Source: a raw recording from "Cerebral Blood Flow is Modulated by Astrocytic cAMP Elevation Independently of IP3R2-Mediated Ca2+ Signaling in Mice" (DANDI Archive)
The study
Astrocytes wrap the brain's blood vessels. The authors ask whether a rise in astrocyte cAMP changes vessel diameter, and whether that needs calcium release through the IP3 receptor type 2 (IP3R2). bPAC, a bacterial enzyme that makes cAMP under blue light, was expressed in mouse cortical astrocytes by AAV.

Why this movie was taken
It is one of many recordings, from IP3R2 knockouts and wild-type mice, kept for comparison and not chosen for what it shows. Here an awake female IP3R2 knockout, about 14 weeks, with bPAC in astrocytes gets one blue-light pulse at 14.2-15.2 s. Somatosensory cortex is seen from above with a one-photon macroscope. Left: fluorescence of a red astrocytic calcium indicator (brighter when calcium rises); vessels are dark, single cells are not resolved. Right: smoothed brightness change from the first 14 s (mid-grey none, white +20%, black -20%). The clip is an excerpt, 0 to 89.4 s, 150 frames about 0.6 s apart, each averaging 3 raw frames. An even flash during the pulse is light leak. Blood volume, movement and bleaching also change brightness; motion and bleaching are uncorrected. Scale not recorded.

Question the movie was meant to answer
Without IP3R2, does the astrocyte calcium signal or the appearance of the vessels change after the blue-light pulse, and if so when, where and in which direction?

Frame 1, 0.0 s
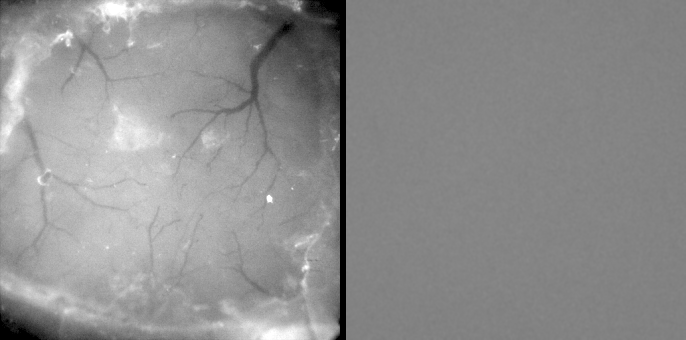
The astrocytes of this awake mouse's somatosensory cortex are at rest before the light pulse: the change map is almost uniformly neutral, so no patch of tissue departs visibly from its early-baseline calcium level. Their calcium indicator gives a diffuse glow, pooled from many cells and their fine processes. Surface vessels cross it as dark, tapering trees, because blood carries no indicator and haemoglobin absorbs light; shape alone does not securely separate arteries from veins. The brighter patches in the parenchyma may mark denser expression, and the bright rim is probably tissue at the window edge.

Astrocyte endfeet ensheath these vessels, whose calibre is set by smooth muscle and pericytes. In other work, Gq-coupled receptors, including those for noradrenaline during arousal, raise IP3, which releases calcium from the endoplasmic reticulum largely through IP3R2. This knockout lacks that route, although entry across the plasma membrane and other stores can still supply calcium.

The pulse will make bPAC produce cAMP directly inside astrocytes, bypassing receptors. The test is whether calcium or vessel appearance then changes without IP3R2. Because blood absorbs the signal, dilation could darken tissue without any fall in calcium.

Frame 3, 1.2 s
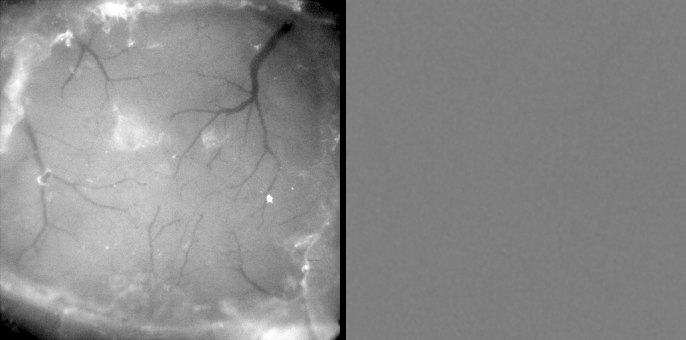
The astrocytes stay at rest, with no local calcium rise or fall over these 1.2 s: no patch of parenchyma separates from its surroundings. The whole field dims very slightly and evenly, by about one percent. Bleaching of the indicator, or a small shift in blood volume, would explain such uniform loss more simply than every astrocyte lowering its calcium together.

The structured feature is a faint darker trace, about 0.3%, along the largest vessel and its first branch and also along the vessel on the opposite side. Separate vessels darkening together suggest a small shared change in blood content, oxygenation or calibre, as vessels show spontaneously in awake cortex in other work; no sideways shift of the brain accompanies it, and the vessel outlines look unchanged. Since bPAC has not yet been lit, this small drift is part of the background against which any later response must be judged.

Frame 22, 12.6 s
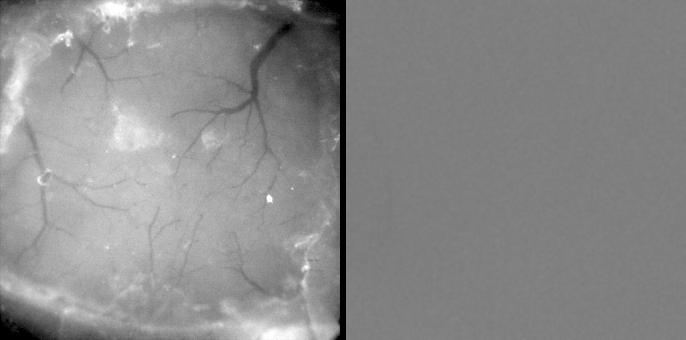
The astrocytes remain at rest through almost the whole pre-light period, with no patch of parenchyma showing a calcium rise or fall from 1.2 to 12.6 s. The field varies evenly by about half a percent up and down. The slight dimming noted earlier did not build up, so steady bleaching now looks a poorer explanation for it than reversible fluctuation, perhaps in blood volume or illumination.

The vessels fluctuate too. The dark trace has gone by 3.0 s, when the vessel opposite the largest trunk, and more weakly the trunk itself, carries an equally faint bright trace of about 0.2-0.3%. It fades, and a similar one returns on both at 9.6-10.2 s while the tissue also brightens slightly. Less or better-oxygenated blood would lighten vessels and tissue together; neither vessel dilates or constricts lastingly. Without IP3R2, resting astrocytes give a flat pooled signal here, although small or unsynchronised events in single cells would be averaged out. bPAC is still unlit, so these ripples set the size a later response must exceed.

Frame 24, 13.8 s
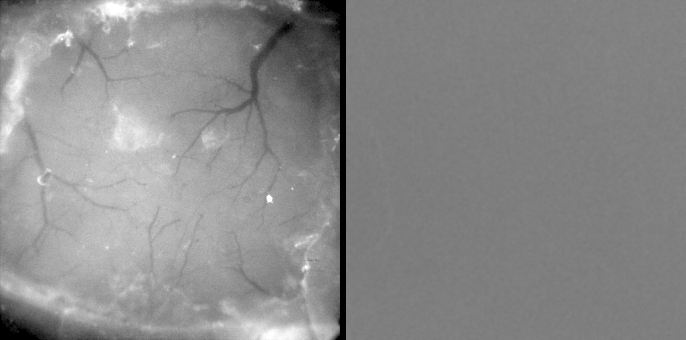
The astrocytes are still at rest in the last moments before the pulse: no patch of parenchyma gains or loses calcium signal, and the field stays within about a percent of its early-baseline level. No light-leak flash appears yet, so there is no sign that bPAC has been lit.

The vessel on the side of the window opposite the largest trunk again shows a barely visible bright trace at 13.8 s, much like the one at 3.0 s. A slight narrowing, with less blood absorbing the glow, or a change in its oxygenation could produce it; the vessel's outline does not visibly change. Its return before stimulation shows that this vessel's signal fluctuates spontaneously, so a similarly faint trace after the pulse could not be credited to cAMP. Because such traces can already involve several vessels at once, a response would have to be clearly larger or last longer.

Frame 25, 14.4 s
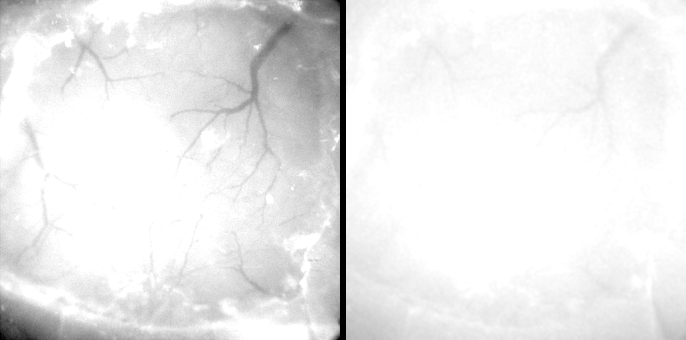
The blue light has now reached the cortex, so the astrocytes' bPAC should be starting to convert ATP to cAMP. This movie carries no cAMP reporter, so that step is inferred. The jump to near or beyond the top of the map's range, across tissue and window rim within one frame, is the expected light leak and hides any calcium change beneath it.

The glare washes out the central parenchyma and the side opposite the largest trunk. That tissue was already among the brightest, so the washout is a poor guide to where the astrocytes receive most blue light, and saturation prevents judging the dose.

Vessels brighten slightly less than their surroundings, probably because haemoglobin absorbs blue light strongly; this is not evidence of dilation, and the largest trunk keeps its outline. In other work, a brief flash to bPAC produces a cAMP signal that takes about ten seconds to fall by half (PMC8522238), so a response could appear once the flash ends.

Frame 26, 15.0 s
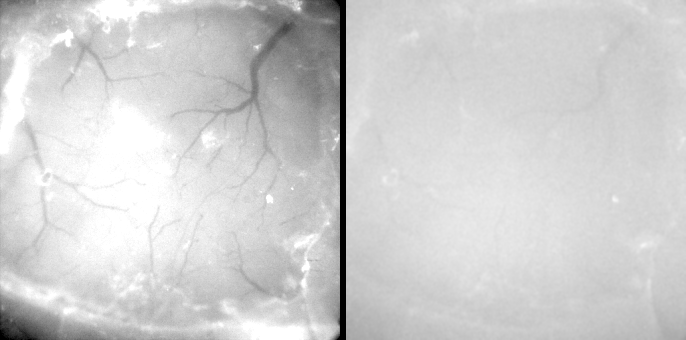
The astrocytes' bPAC should still be making cAMP as the pulse ends, but no calcium or vessel response can be read yet. Signal remains raised almost evenly, by roughly 12-15%, across parenchyma, vessels and window rim. Tissue-wide calcium release would not be expected to brighten the rim this way, so residual light leak is the simpler source. This frame probably averages the last of the pulse with darkness after it, so the drop from 14.4 s is not a calcium fall.

The vessels near the centre are visible again because the glare has receded, not because they have filled or dilated. The largest trunk keeps its outline; its slightly darker trace again fits weaker leak over absorbing blood. The leak is only slightly weaker beside the largest trunk than elsewhere in the parenchyma, so any strongly patchy signal once the light is off would need another source.

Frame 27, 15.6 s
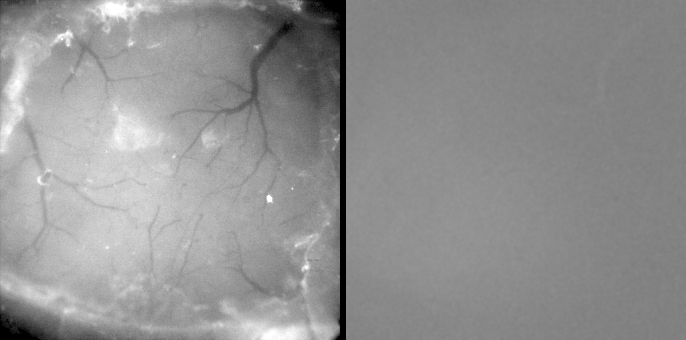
The astrocytes' indicator signal has not fully returned to rest half a second after the pulse. The field drops abruptly, confirming that the earlier jump was mostly leak, but parenchyma away from the largest trunk stays almost 3% above baseline and the centre about 2%, against pre-light fluctuations below 1%. Tissue beside the trunk keeps only about 0.4% and the nearby window rim about 1%. The leak itself was nearly even, so lingering light does not account for this pattern.

bPAC-made cAMP should already be present, so an early calcium rise that does not need IP3R2 is possible. The regional pattern could follow stronger expression or a higher blue dose. Blue light acting on the indicator is the other candidate: some red indicators built on mApple brighten after it without calcium (PMC4846379). Whether the excess grows or decays next should help separate them.

The largest trunk carries a faint brighter trace, opposite to dilation and only slightly above its pre-pulse fluctuations, and its outline is unchanged. No cAMP-driven vessel response is evident yet.

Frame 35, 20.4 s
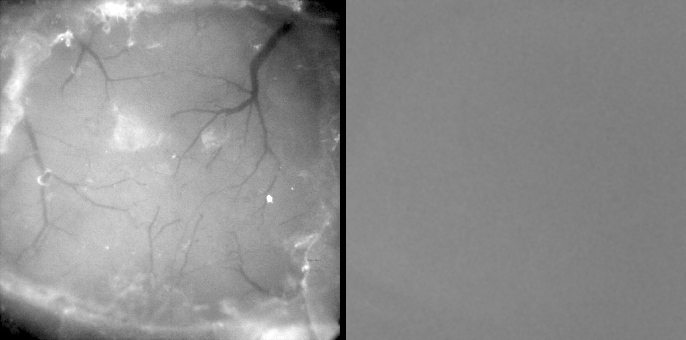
The astrocytes' indicator signal climbs further after the blue light is off, then decays over seconds. In parenchyma away from the largest trunk it reaches about 4% above baseline at 16.2 s, with nearly 3% at the centre, 2% at the rim and under 1% beside the trunk; it falls to half that peak by about 20 s. In other work, light-activated R-GECO1 relaxes within about a second (PMC3586699), so continued rise and slow decay fit that artefact poorly, although this indicator may behave differently. A modest calcium rise not requiring IP3R2 is therefore plausible but unproven.

The vessels darken briefly against this brighter tissue. The vessel opposite the largest trunk is darkest at 16.8-17.4 s, by about 0.6%, and fainter dark traces cover the other trees, including the trunk, until about 18.6 s. Blood carries no indicator, so vessels naturally lag brightening tissue; the trunk's trace, where the excess is small, also allows slightly more blood. Darker vessels argue against blood loss as the source of the tissue excess. The trunk's width does not measurably change, so no dilation is resolved.

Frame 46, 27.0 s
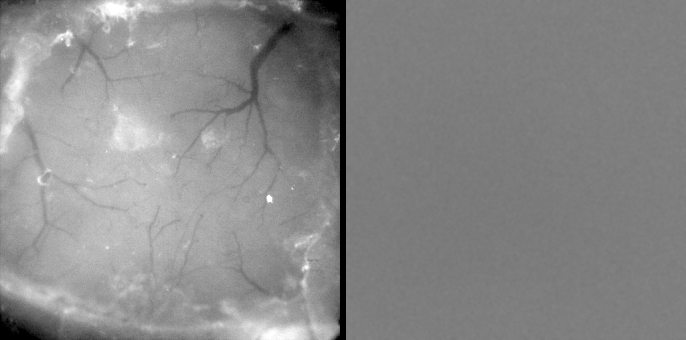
The astrocytes' indicator signal completes its return to the pre-pulse level, with no delayed calcium rise visible 12 s after the light. It rebounds at 21.0-21.6 s to about 2% away from the largest trunk, crosses baseline at about 25 s and lies about 0.7% below it in the centre by 27.0 s. The rebound is more even than the first excess, reaching about 1.3% beside the trunk too, so it may have a different cause.

The vessels supply a clue. At 21.0-21.6 s the largest trunk, its branches and the vessel opposite brighten together by 0.3-0.5%, more than any trace before the light, with weaker repeats at 22.8-23.4 and 25.8-26.4 s. Blood that absorbs less, through smaller content or better oxygenation, would lighten vessels and tissue together. Outlines hold, so no calibre change is resolved.

If bPAC raised cAMP as expected, the rise has so far produced neither sustained calcium elevation nor lasting visible calibre change without IP3R2. Weaker effects, or a failure to raise cAMP, remain possible.

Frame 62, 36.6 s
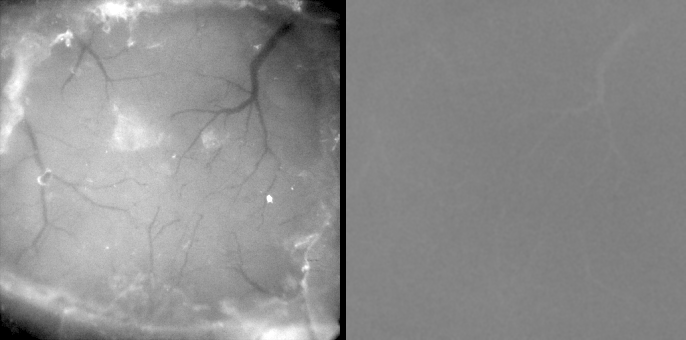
The vessels brighten in two waves while the astrocytes show no local calcium rise up to about 21 s after the light. From 28.8 s the vessel opposite the largest trunk, the trunk and smaller vessels brighten together, by about 0.5% at 29.4-30.0 s, and fade slowly to 0.2% by 33.6 s. A stronger wave starts at 35.4 s, peaks on the trunk at 36.0 s, near 0.8%, and still covers the tree at 36.6 s.

In the second wave the trunk lightens across its width and loses about a tenth of its contrast with the tissue, while its width stays within a few percent. Bright specks stay sharp and the sideways shift is only about 1% of the trunk's width, so defocus or movement explains it poorly. Less absorbing blood, through lower content or better oxygenation, fits better, in the direction opposite to dilation. This late, spontaneous fluctuation is as plausible as cAMP.

Pooled tissue signal is lowest at 28.2-28.8 s, about 1.5% below baseline in the centre, and returns to just above neutral at 36.6 s. Blood carries no indicator, so vessels also look slightly brighter whenever tissue dims around them.

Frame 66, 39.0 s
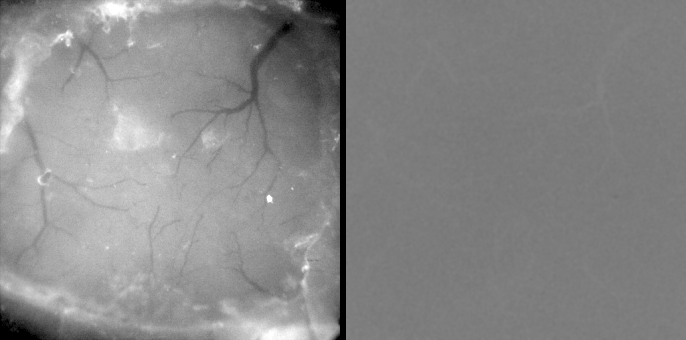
The astrocytes still show no local calcium rise by 39.0 s, about 24 s after the light. Their pooled signal slips evenly from just above neutral to about half a percent below baseline, so the small rise at 36.6 s was another reversible fluctuation. Slightly more absorbing blood, or slightly lower calcium, could cause the dip.

The vessels do not hold their brightening. It weakens on the largest trunk at 37.2 s, is nearly gone at 37.8-38.4 s, then returns along the trunk, first branches and opposite vessel at 39.0 s. A sustained cAMP-driven constriction would not be expected to vanish and reappear within two seconds. A rapid ripple in blood content or oxygenation fits this better; bright specks in the window stay sharp throughout and the brain shifts by no more than about 1% of the trunk's width, so movement or defocus is a weaker explanation. The trace returns while the tissue is dimmer, so the two signals need not be exactly in step. Vessel outlines are unchanged.

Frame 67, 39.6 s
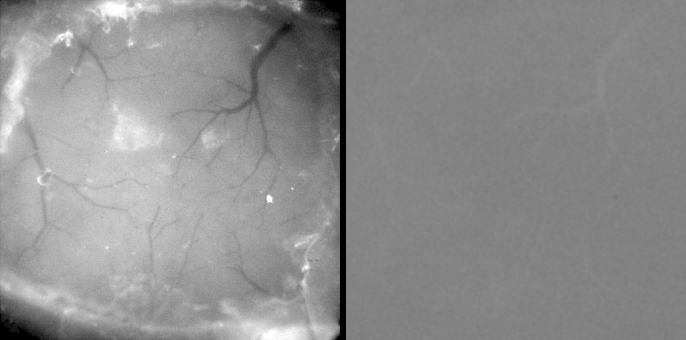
The vessels brighten together again: the largest trunk and its first branches strengthen from their 39.0 s trace, to about 0.7% on the trunk, and fainter ones appear on vessels across the window. Tissue signal also rises evenly by about a percent, to just above neutral, much as at 36.6 s. Less absorbing blood, through reduced filling, slight narrowing or better oxygenation, would lighten vessels and parenchyma together, so a shared blood change is now the more plausible reading. The trunk is lighter across its width, without a dark partner on either side and without becoming wider, which argues against both a sideways shift and defocus; bright specks stay sharp.

The astrocytes show no local calcium rise; a small synchronous one could hide in the even brightening. Vessel outlines are unchanged. The wave involves several vessels, but so did weaker ones before the light, and this one comes 24 s after it and follows a near-disappearance. A spontaneous vascular fluctuation, perhaps with arousal, remains at least as plausible as delayed cAMP-driven constriction.

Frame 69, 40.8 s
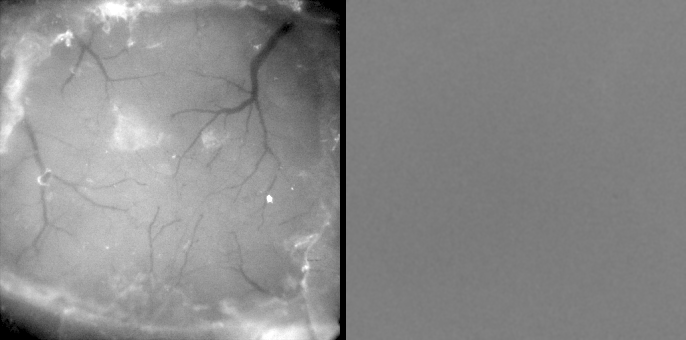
The vessels lose their second brightening over about a second. At 40.2 s the largest trunk still carries most of it, about 0.5% against 0.7% at 39.6 s, and fainter traces remain on its branches and on the vessels opposite; by 40.8 s the trees have nearly blended back into the tissue. A sustained cAMP-driven constriction should not reverse this fast, so a brief change in blood content, oxygenation or calibre remains the better reading. Vessel outlines are unchanged.

The parenchyma follows the same course: its signal is still high at 40.2 s, slightly above 39.6 s, and falls with the vessels to below baseline at 40.8 s. Vessels and tissue fading together support the idea that one change in light absorption by blood lightened both, with the tissue perhaps trailing by a fraction of a second.

The astrocytes show no local calcium rise or fall. The late dip is diffuse and within the range of earlier fluctuations, so it is not evidence of falling calcium.

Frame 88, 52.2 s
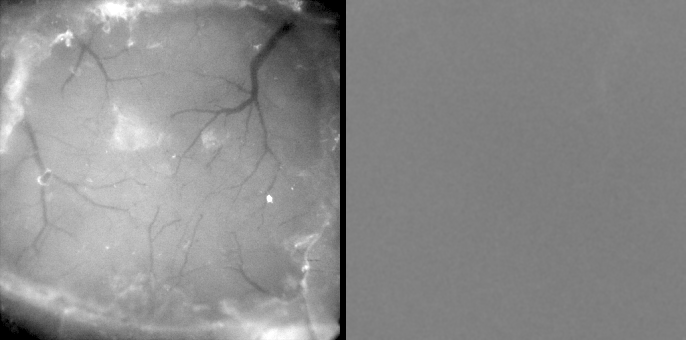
The astrocytes stay near their resting signal, with no patch of parenchyma gaining or losing calcium up to 37 s after the light. Their pooled glow sits about a percent below baseline at 41.4-43.2 s and again around 46.8 s, then drifts back to near neutral by 52.2 s. This even wavering matches earlier fluctuations, and its recovery argues against progressive bleaching or a lasting fall in calcium.

The vessels keep rippling every two to three seconds. The largest trunk brightens at 44.4, 46.8-48.0, 49.2-50.4 and 52.2 s, most strongly at 49.8 s, about 0.6%, when its branches and vessels across the window join in; it comes close to neutral between several of these. The stronger waves of 36.0 and 39.6 s are not matched, and every outline holds. Such a rhythm fits spontaneous variation in blood content, oxygenation or calibre better than a steady cAMP effect, although slow breathing-related movement sampled too sparsely could contribute. Without IP3R2, therefore, no sustained calcium rise or dilation has appeared, although cAMP itself remains unmeasured.

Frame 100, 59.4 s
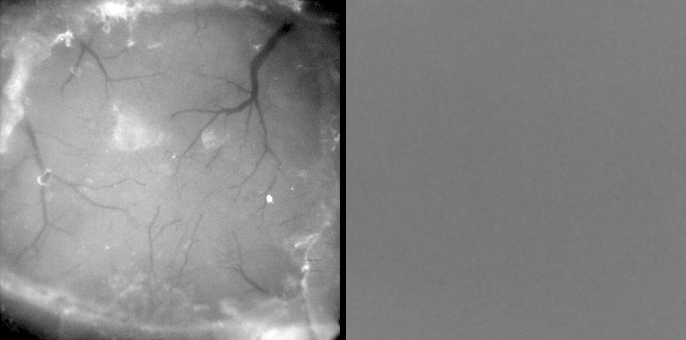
The astrocytes stay at their resting signal from 52.2 to 59.4 s, up to 44 s after the light, and no patch of parenchyma shows a calcium rise or fall. Their pooled glow wavers between about neutral and a percent below baseline: it is lower at 53.4-54.6 s, recovers at 55.8 s, dips at 57.0 s, partly recovers at 58.2 s and is low again at 59.4 s. Such quick, even reversals do not suggest a slow cAMP-driven calcium change. Small shifts in blood volume, pulse or breathing sampled too slowly to follow, or unsteady illumination are likelier, and the frames cannot separate them.

The largest trunk loses its residual bright trace and blends into the tissue by 59.4 s, so that trace was not a lasting narrowing. No vessel outline widens or narrows visibly. Without IP3R2, the late period therefore still shows no sustained calcium or calibre response, though diameter changes too small to resolve remain possible.

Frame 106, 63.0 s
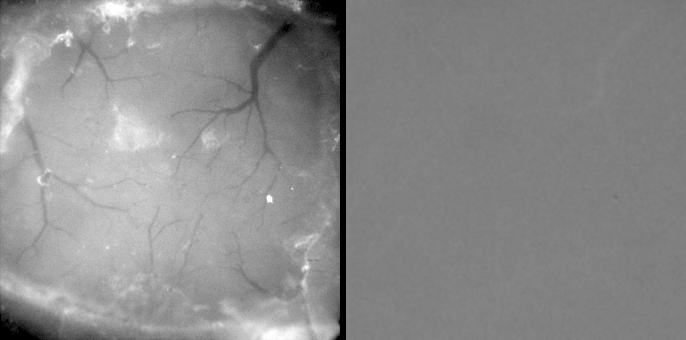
The surface vessels begin another brief brightening, after staying blended into the tissue until 61.8 s. Faint bright traces appear at 62.4 s on the largest trunk, the vessel opposite and a small vessel between them. By 63.0 s the trace is clearer along the trunk and its first branches, while the others have mostly faded. Tissue signal rises evenly with it, from about a percent below baseline to neutral or just above.

This resembles the 36.6 and 39.6 s episodes but is weaker. Slight narrowing or less blood would lighten vessels and tissue together, perhaps during an arousal change. The small mark at the bright deposit also returns, as it did then, so brain movement or defocus accompanying the animal's behaviour is at least as likely. Recurrence 47 s after the light favours a spontaneous process over a delayed cAMP effect.

The astrocytes show no local calcium rise, although a small, field-wide one could hide in the even brightening. Vessel outlines are unchanged.

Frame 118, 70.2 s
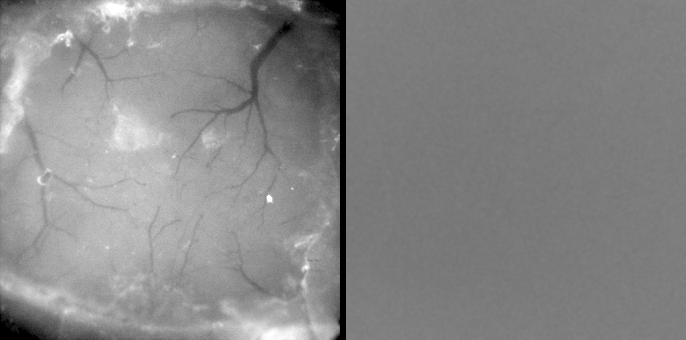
The astrocytes' pooled tissue signal jumps evenly at 63.6 s to about 1% above baseline, its highest level in some 40 s, and is back to neutral at 64.2 s. The rise includes tissue beside the largest trunk and the window rim and lasts one frame, so a passing fall in absorbing blood or a small movement fits better than calcium release.

The surface vessels lose this brightening gradually: the trunk holds a weak trace until about 66.0 s. The trend then reverses, and at 66.6-67.2 s the vessel opposite, followed by the trunk, its branches and other trees, turns slightly dark, by 0.2-0.3%, much as before the light, before brightening faintly again at 68.4-69.0 s. More blood, or less oxygenated blood, would do this while tissue dims, as it does at 67.2 s. No vessel outline widens, so this is not a resolved dilation.

The pooled signal recovers at 69.0 s and dips again at 70.2 s, slightly deeper in the central parenchyma than at the rim, so part of it probably arises in the tissue. The reversals within about a second argue against a slow cAMP-driven decline. No discrete calcium patch appears, 55 s after the light.

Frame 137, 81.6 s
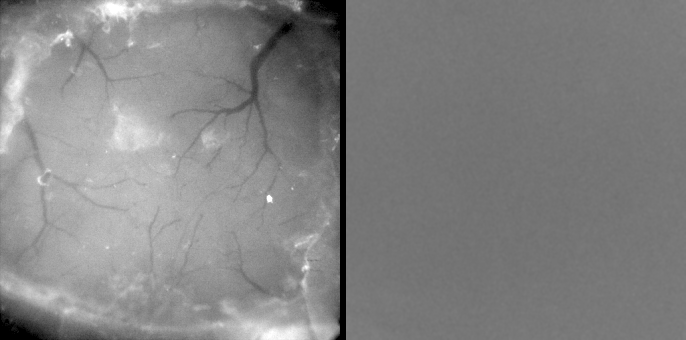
The astrocytes still produce no local calcium patch up to 66 s after the light, but their pooled signal ends this interval slightly low. It recovers from the 70.2 s dip to about neutral by 78.0 s, then falls to perhaps 2% below baseline at 81.6 s, among the lowest levels so far. As at 70.2 s, the central parenchyma seems to dim a little more than the window edge, so the tissue probably contributes. Slightly more absorbing blood would do this, as would a small calcium fall, or bleaching that affects the indicator most where it is strongly excited. Only persistence would set this apart from the earlier reversible dips.

The vessel opposite the largest trunk brightens barely visibly at 73.8-75.6 s, and the trunk at 73.8-79.8 s; both traces are essentially gone by 81.6 s. Minor calibre or blood-content fluctuation, or slight brain movement, suffices to explain them. Vessel outlines hold, so no lasting dilation or constriction is visible.

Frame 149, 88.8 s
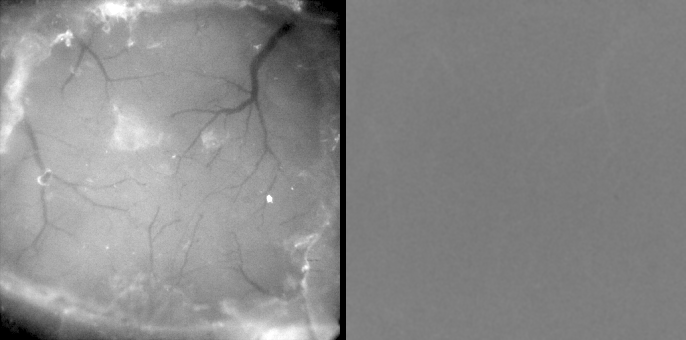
The surface vessels brighten twice more in this interval. The largest trunk brightens from 82.8 s and, at 85.2-85.8 s, together with its branches and vessels across the window, by about 0.5%; all fade by 87.0-87.6 s, then return at a similar strength at 88.8 s. Both waves resemble the ripples seen since about 21 s after the start and lie a little above the 0.3% reached before the light. Less or better-oxygenated blood, or slight narrowing, would do this; bright specks stay sharp and the brain shifts by no more than about 1% of the trunk's width, so movement or defocus is less convincing. Vessel outlines hold.

The astrocytes show no calcium patch 73 s after the light. Their pooled signal wavers, low at 85.2 and 87.6 s, but by 88.8 s returns to within about a percent of baseline. The 81.6 s dip was therefore mostly reversible, not bleaching or a lasting calcium fall.

Overall, this knockout recording shows one clear response to the pulse, the indicator's rise of a few percent that faded within about ten seconds, and no sustained dilation or constriction. Without a cAMP readout or a control lacking bPAC, it cannot show that calcium caused the rise.

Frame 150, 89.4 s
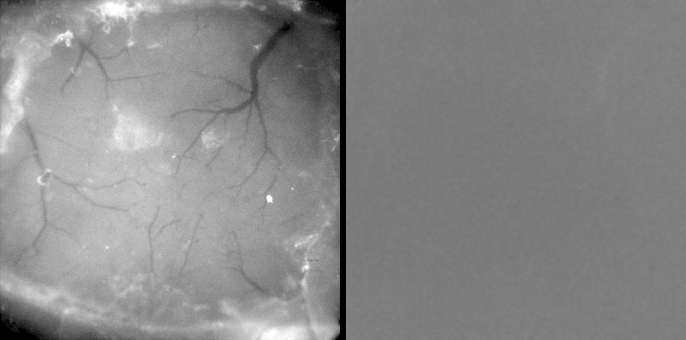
The surface vessels begin to lose their latest brightening: the largest trunk eases from about 0.5% to 0.4% and keeps a visible trace with its first branch, one vessel across the window stays faintly bright, and the vessel opposite has nearly blended into the tissue. The recording stops before the fall is complete, but it follows the course of earlier ripples, which argues for a passing change in blood content or oxygenation. Vessel outlines hold.

The astrocytes show no calcium patch 74 s after the light. Their pooled signal stays within about a percent of baseline, perhaps slightly lower in central parenchyma, which is no more than the usual flicker.

The recording therefore ends close to where it began, with no lasting calcium or calibre change after the pulse. The rise in the first seconds afterwards is real, but its cause remains unsettled, and small calibre changes could have gone unresolved.

